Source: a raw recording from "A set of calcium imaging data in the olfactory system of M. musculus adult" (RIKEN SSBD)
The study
The authors use in vivo two-photon GCaMP imaging in adult mice to compare activity during nasal airflow (natural breathing, artificial sniffing or continuous flow) and during odors at several dilutions, in sensory neurons, their axon terminals in glomeruli, and mitral/tufted cells.

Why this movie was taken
It is one trial of a series pairing benzaldehyde or valeraldehyde with periodic or continuous airflow; it was not chosen for its content. It films olfactory bulb mitral/tufted cells (dendrites in glomeruli, inferred); GCaMP variant not recorded. Odor: valeraldehyde 1:100; airflow: periodic, one artificial sniff per 0.6 s (both inferred). Stimulus times are not recorded; odor onset near 54 s is inferred from other trials' signal timing. Both panels show the same 509 x 24 µm strip, 0.66 µm per pixel. Top: fluorescence (gray, brighter with more calcium). Bottom: dF/F against the 47-52 s mean, blurred 4 µm: black no change, red +30%, yellow +80%, white +150% or more, blue -25%, cyan -50%. 207 frames, 0.106 s apart, each the mean of 3 scans, cover 47.0-68.8 s of a 76 s recording. No motion or bleaching correction; detector offset not subtracted.

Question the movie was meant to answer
Does fluorescence along the strip change with the artificial sniffs or with the odor, and if so where, when and in which direction?

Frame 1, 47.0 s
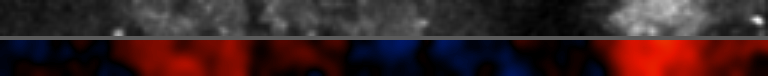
Mitral and tufted cells, the output neurons of the olfactory bulb, are being filmed where their apical dendrites probably branch inside glomeruli. Each glomerulus pools axons from sensory neurons expressing one odorant receptor. These axons release glutamate onto the tufts, while local periglomerular and short-axon cells restrain both sides, so an odor can raise calcium in some glomeruli and lower it in others. Other work shows that many sensory neurons also respond to the pressure of airflow, so sniffing without odor can drive the bulb rhythmically. The trial asks how this airflow drive, one artificial sniff per 0.6 s, combines with valeraldehyde, expected near 54 s.

The bulb is still in its pre-odor state, but its glomeruli are not equally active. GCaMP reports calcium well above the local 47-52 s mean in the brightest glomerulus, a patch roughly 65 µm wide near one end of the strip, and a smaller rise in a broader, dimmer region toward the other end. The neuropil between them sits close to its mean or slightly below. Such compartment-sized differences suggest that each tuft follows its own glomerular input. This could be a sniff-locked peak or a spontaneous burst; one frame cannot separate them, and only repetition at 0.6 s would favor the sniff.

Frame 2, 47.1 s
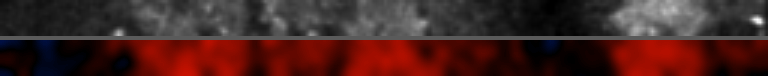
A middle stretch of neuropil, about 70 µm wide, has now joined the active compartments: its GCaMP signal goes from slightly below its mean to roughly 20% above it within 0.1 s. The brightest glomerulus has already slipped a little from its earlier level, while the broad, dimmer region holds its rise. Because one compartment climbs as another eases, a uniform brightness change is unlikely, although brain movement could still contribute.

The middle stretch, earlier treated as quiet neuropil between active glomeruli, probably contains a glomerulus of its own. If a sniff is driving this, its tufts are peaking later than those of the brightest glomerulus. Other work shows that glomeruli differ in their timing within the sniff cycle, set by how soon their sensory axons fire and by how strongly local interneurons delay or curb the tufts. One step this size could also be spontaneous activity or noise, so the order needs to recur every 0.6 s.

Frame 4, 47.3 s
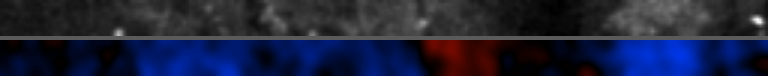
The tufts in most active glomeruli are losing calcium together, while a compartment about 50 µm wide beside the middle glomerulus runs late. Over 0.2 s, GCaMP in the brightest glomerulus swings from roughly 20% above its mean to about 20% below. The broad, dim region and the middle glomerulus also drop below theirs, by roughly 10%, the middle one slightly later. The late compartment rises to about 15% as the others fall, peaks about 0.1 s after the middle glomerulus, and stays above its mean.

Falling below the mean need not signal inhibition: if the tufts pulse with each sniff, the mean includes those peaks, and these dips are the troughs. Sensory input probably wanes between sniffs, with periglomerular inhibition perhaps hastening the fall. The late compartment is probably a separate glomerulus with slower or more delayed drive. Small bright spots keep their place and much of their brightness, so brain movement is a weaker explanation. Sniff locking still needs a repeat near 47.7 s.

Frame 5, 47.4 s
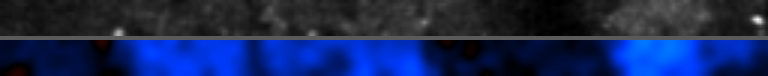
The tufts are moving deeper into a shared low-calcium phase, and the late compartment has now begun its own fall. Its GCaMP signal drops from about 10% above its mean to about the mean within 0.1 s, while the neighbouring middle glomerulus sinks to roughly 20-25% below. The broad, dim region reaches a similar depth. The brightest glomerulus goes lowest, near 30% below, but more slowly than before, as expected if calcium clearance and unbinding from GCaMP are approaching a floor.

The late compartment therefore made a brief, delayed pulse rather than a sustained rise, which fits slower or later drive within one cycle. Sensory axons have probably stopped releasing much glutamate, and pumps and exchangers are clearing calcium from the dendrites; extra interneuron inhibition is possible but not needed. The stretch between the late compartment and the brightest glomerulus stays near its mean, which argues against uniform dimming. Recovery within the next 0.3 s would support sniff locking.

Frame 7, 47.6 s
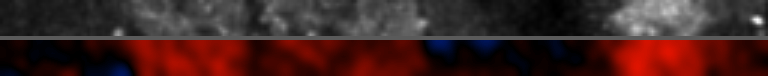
The tufts have entered a second calcium pulse, about 0.6 s after the first, which supports drive by the artificial sniff. The brightest glomerulus leads, going from near 30% below its mean to roughly 15% above within 0.1 s, then climbing more slowly to about 25%. The broad, dim region recovers over the same step only to just below its mean. The middle glomerulus is still about 20% below. Both then rise above their means, the broad region to nearly 20% and the middle one, still climbing, to about 10%.

The middle glomerulus thus lags the brightest one again, so their order is probably a property of each glomerulus: earlier or stronger sensory input in one, weaker input or more interneuron delay in the other. The late compartment still sits near or slightly below its mean, as expected if its pulse is yet to come, near 47.8 s. Small bright spots stay in place, making movement unlikely. Two pulses cannot yet exclude spontaneous rhythm.

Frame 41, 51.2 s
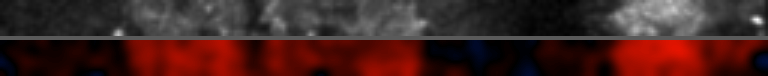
The bulb is holding a steady pre-odor rhythm. After 3.6 s, six sniff periods, the tufts are back in nearly the same state: GCaMP is again about 25% above the mean in the brightest glomerulus and 15-20% above in the broad region and middle glomerulus. Matching phase and similar height after so many cycles make sniff drive much likelier than spontaneous bursting, though stimulus times are not recorded. Neither adaptation nor odor recruitment is evident.

The order also recurs. The brightest glomerulus rebounds from nearly 30% below its mean to about 15% above within 0.1 s, while the middle one is still about 15% below. The late compartment is faintly raised as the brightest falls through its mean, then sits near its mean now, so its delay persists with a weaker pulse. Rises outpace the roughly 0.4 s falls, which fits synchronized glutamate release followed by slower calcium clearance and GCaMP unbinding.

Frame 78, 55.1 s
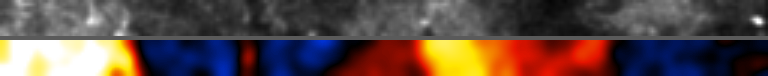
Valeraldehyde has probably reached the nose, and the bulb now shows odor recruitment on top of its sniff rhythm. Every compartment was near or below its mean at 54.5 s. Within 0.2 s, GCaMP in the nearly silent tufts at the far end, beyond the broad region, climbed to 150% or more above their mean and rivalled the brightest glomerulus in raw signal. The late compartment rose almost as far, and the dim stretch between it and the brightest glomerulus by about 65%. The far-end tufts and late compartment stay high as other tufts fall, so strong receptor drive probably outlasts the sniff.

Two airflow-driven glomeruli also gain from the odor. The middle glomerulus peaks near 60%, not 20-25%, and the brightest near 55%, about twice its earlier height, before dipping slightly below its mean. Valeraldehyde probably adds to their sniff input. The broad region keeps its usual pulse, which argues against movement. The stretch between it and the middle glomerulus rises only about 3% instead of 13%, perhaps through interneuron inhibition, though one cycle cannot show this.

In this first odor cycle the recruited tufts and the middle glomerulus rise one step before the brightest one, so the earlier order depends on the stimulus and is not fixed for each glomerulus.

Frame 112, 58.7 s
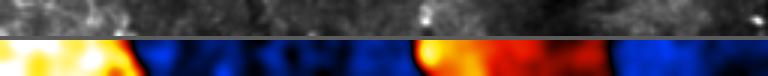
The bulb is now in a sustained odor state, with sniff pulses riding on raised calcium in the recruited glomeruli. Over a cycle ending here, the far-end tufts swing from about 110% above their pre-odor mean to beyond 150%. The late compartment swings from about 45% to nearly 140%, and neither returns to baseline. Valeraldehyde receptors probably keep releasing glutamate between sniffs, while calcium clearance and GCaMP unbinding are too slow to empty the dendrites. Their peaks hardly decline over seven cycles, so they show little adaptation.

The brightest and middle glomeruli respond to the odor in pulses instead: each still climbs to about 50%, twice its pre-odor peak, and falls 10-20% below its mean between sniffs. The broad region behaves differently. Its pulse grew to about 35% in the second odor cycle, then shrank to about 15%, below its pre-odor size, so adaptation or interneuron inhibition is probably curbing it.

The middle glomerulus now rises and peaks with the brightest one instead of 0.1 s after it, while the broad region has slipped to about 0.1 s behind. Odor drive probably brings the middle glomerulus to threshold earlier in the sniff.

A spot about 8 by 13 µm bordering the late compartment has brightened over several cycles and stays bright through the trough, perhaps a tufted cell body or thick dendrite accumulating calcium. Nearby landmarks keep their place, so focal drift is a weaker explanation.

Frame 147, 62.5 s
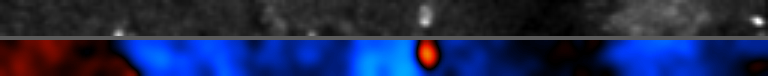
The odor-driven state has collapsed while the sniff rhythm continues, so valeraldehyde has probably been withdrawn. The far-end tufts fell from nearly 150% at 60.4 s to about 25% by 61.2 s and now sit roughly 10-15% above their pre-odor mean. The late compartment sits slightly below its mean, with almost no pulse.

The middle glomerulus reversed most sharply: it missed its next pulse and sank to about 35% below its mean by 61.2 s. At the same moment, the stretch between it and the broad region, damped during the odor, gave its largest pulse, about 18% near 60.9 s, which could be release from inhibition.

Airflow-driven glomeruli still pulse, but more weakly and from a lower level. The brightest one peaks just below its mean, not 25% above, and falls near 35% below. The broad region barely reaches its mean, and the middle glomerulus stays below it. This could reflect adapted sensory axons or lingering interneuron inhibition. In other work, calcium suppression in these cells was nearly always matched by reduced glutamate input (PMC8059884), which favors a sensory origin. Fixed bright spots keep their place and brightness, so bleaching or drift is a weaker explanation.

The brightest glomerulus again rises about 0.1 s before the broad one and 0.1-0.2 s before the middle one, so the pre-odor order has returned. The small spot remains about 30-50% raised and decays over seconds with only small pulses, fitting slow calcium clearance in a soma or thick dendrite.

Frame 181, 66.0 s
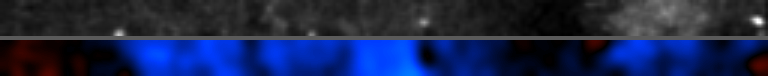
The bulb is returning to its pre-odor sniff rhythm, but glomeruli recover unequally. Over the latest cycle, the middle glomerulus again peaks close to 20% above its mean, near its pre-odor height, while the broad region reaches only about 10% and the brightest glomerulus about 8%, a third of its earlier peak. This gradual rebound makes bleaching or lasting focal drift a weaker explanation for the dip at 62.5 s, and favors reversible sensory adaptation or interneuron inhibition that is now fading.

The brightest glomerulus still rises and falls first, the broad region follows, and the middle one lags by about 0.1 s.

The far-end tufts keep a small, late pulse, from near their mean to about 10% above, perhaps from residual odor. The late compartment stays about 10% below its mean without a clear pulse, possibly through inhibition or depressed input.

The small spot has fallen from about 50% to near its mean, consistent with slow calcium clearance. It now pulses weakly with the middle glomerulus.

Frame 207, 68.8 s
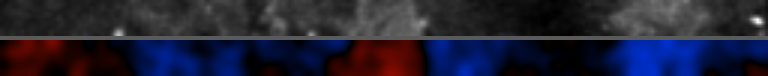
The bulb ends in an airflow-driven rhythm close to its pre-odor state, with some glomeruli still altered by the odor episode. The brightest glomerulus again leads, jumping from about 30% below its mean to just above it within 0.1 s. The broad region and middle glomerulus rise above their means one step later. The middle one peaks last, near 25% above its mean, as the brightest is already falling, so their tufts receive the same sniff with different delays.

Recovery is uneven. The middle glomerulus has regained its pre-odor height, having climbed steadily from pulses that stayed below its mean just after the odor. The brightest one reaches only 12-16%, still short of 25%, and the broad region about 10%, not 20%, probably from residual adaptation or inhibition. The late compartment stays about 10% below its mean and its already small pulse is almost gone. Landmarks in the strip keep their place and brightness, so suppression or depressed input is likelier than bleaching or drift. The far-end tufts remain slightly raised with a weak pulse, which fits lingering valeraldehyde or slow recovery.

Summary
Mitral and tufted cells relay each glomerulus's sensory input, shaped by local interneurons, and GCaMP here probably reports calcium in their dendritic tufts. From 47.0 to 54.5 s, the brightest glomerulus, the broad region and the middle glomerulus pulsed every 0.6 s, about 20-25% above and below their means, with the brightest first and the middle one 0.1 s later. The sniff probably drove glutamate release from their sensory axons. From 54.6 s, the almost silent far-end tufts and the late compartment rose by about 140-150% or more within 0.2 s, probably through valeraldehyde receptors. Calcium stayed raised there until about 60.5 s, dipping with each sniff but never emptying. The middle and brightest glomeruli roughly doubled their pulses but fell below their means between sniffs, while the broad region's pulses grew briefly and then shrank. Most of the odor response decayed within 1 s. The middle glomerulus then sank about 35% below its mean, other airflow pulses weakened, and the late compartment nearly lost its pulse. By 66.0-68.8 s the rhythm had largely returned, but unequally.

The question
Yes, to both, although stimulus times are inferred. Sniff-period changes go above and below the mean in the brightest, broad and middle regions; the pre-odor dips are probably troughs, not proven inhibition. The same strip filmed under continuous flow lacks this rhythm before odor, which supports airflow as the cause. The odor adds large, sustained increases in the far-end tufts and late compartment, about 65% in the dim stretch beside the brightest glomerulus, and sniff-locked increases in the middle and brightest glomeruli, from 54.6 to about 60.5 s. Afterwards several regions fall below their earlier level. A second valeraldehyde trial repeats the pattern, while benzaldehyde recruits a different set of glomeruli, so the map depends on the odor. There is no odor-free trial here to separate odor from valve or flow changes.

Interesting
1. Airflow and odor sensitivity overlap only partly: the far-end tufts barely pulse before odor, then respond most strongly, the middle and brightest glomeruli follow both, and the broad region follows mainly airflow. Sensory neurons may differ in mechanosensitivity separately from odor tuning. The separation is clear here; the cause is uncertain. Compare sniff and odor maps in axon terminals and tufts across odors, with continuous flow.

2. Odor rearranges the sniff order. The middle glomerulus moves from 0.1 s behind the brightest one to in step with it, while the broad region slips to 0.1 s behind; the old order returns after odor. Input timing or interneuron delay could set it. I am fairly sure of the shift, which holds over many cycles, though lags are about one frame. Image faster with recorded sniff times, and block GABA receptors.

3. Activity drops after odor and recovers unevenly: the middle glomerulus regains its pre-odor pulse by 68.8 s, the brightest and broad regions do not, and the late compartment stays about 10% low. The drop repeats in the second trial and landmarks stay stable, so bleaching or drift is unlikely. It could be sensory adaptation or lingering inhibition; other work finds that calcium suppression in these cells usually follows reduced glutamate input (PMC8059884). My confidence in the cause is low. Repeat with longer recording, blank trials and simultaneous axon-terminal imaging.

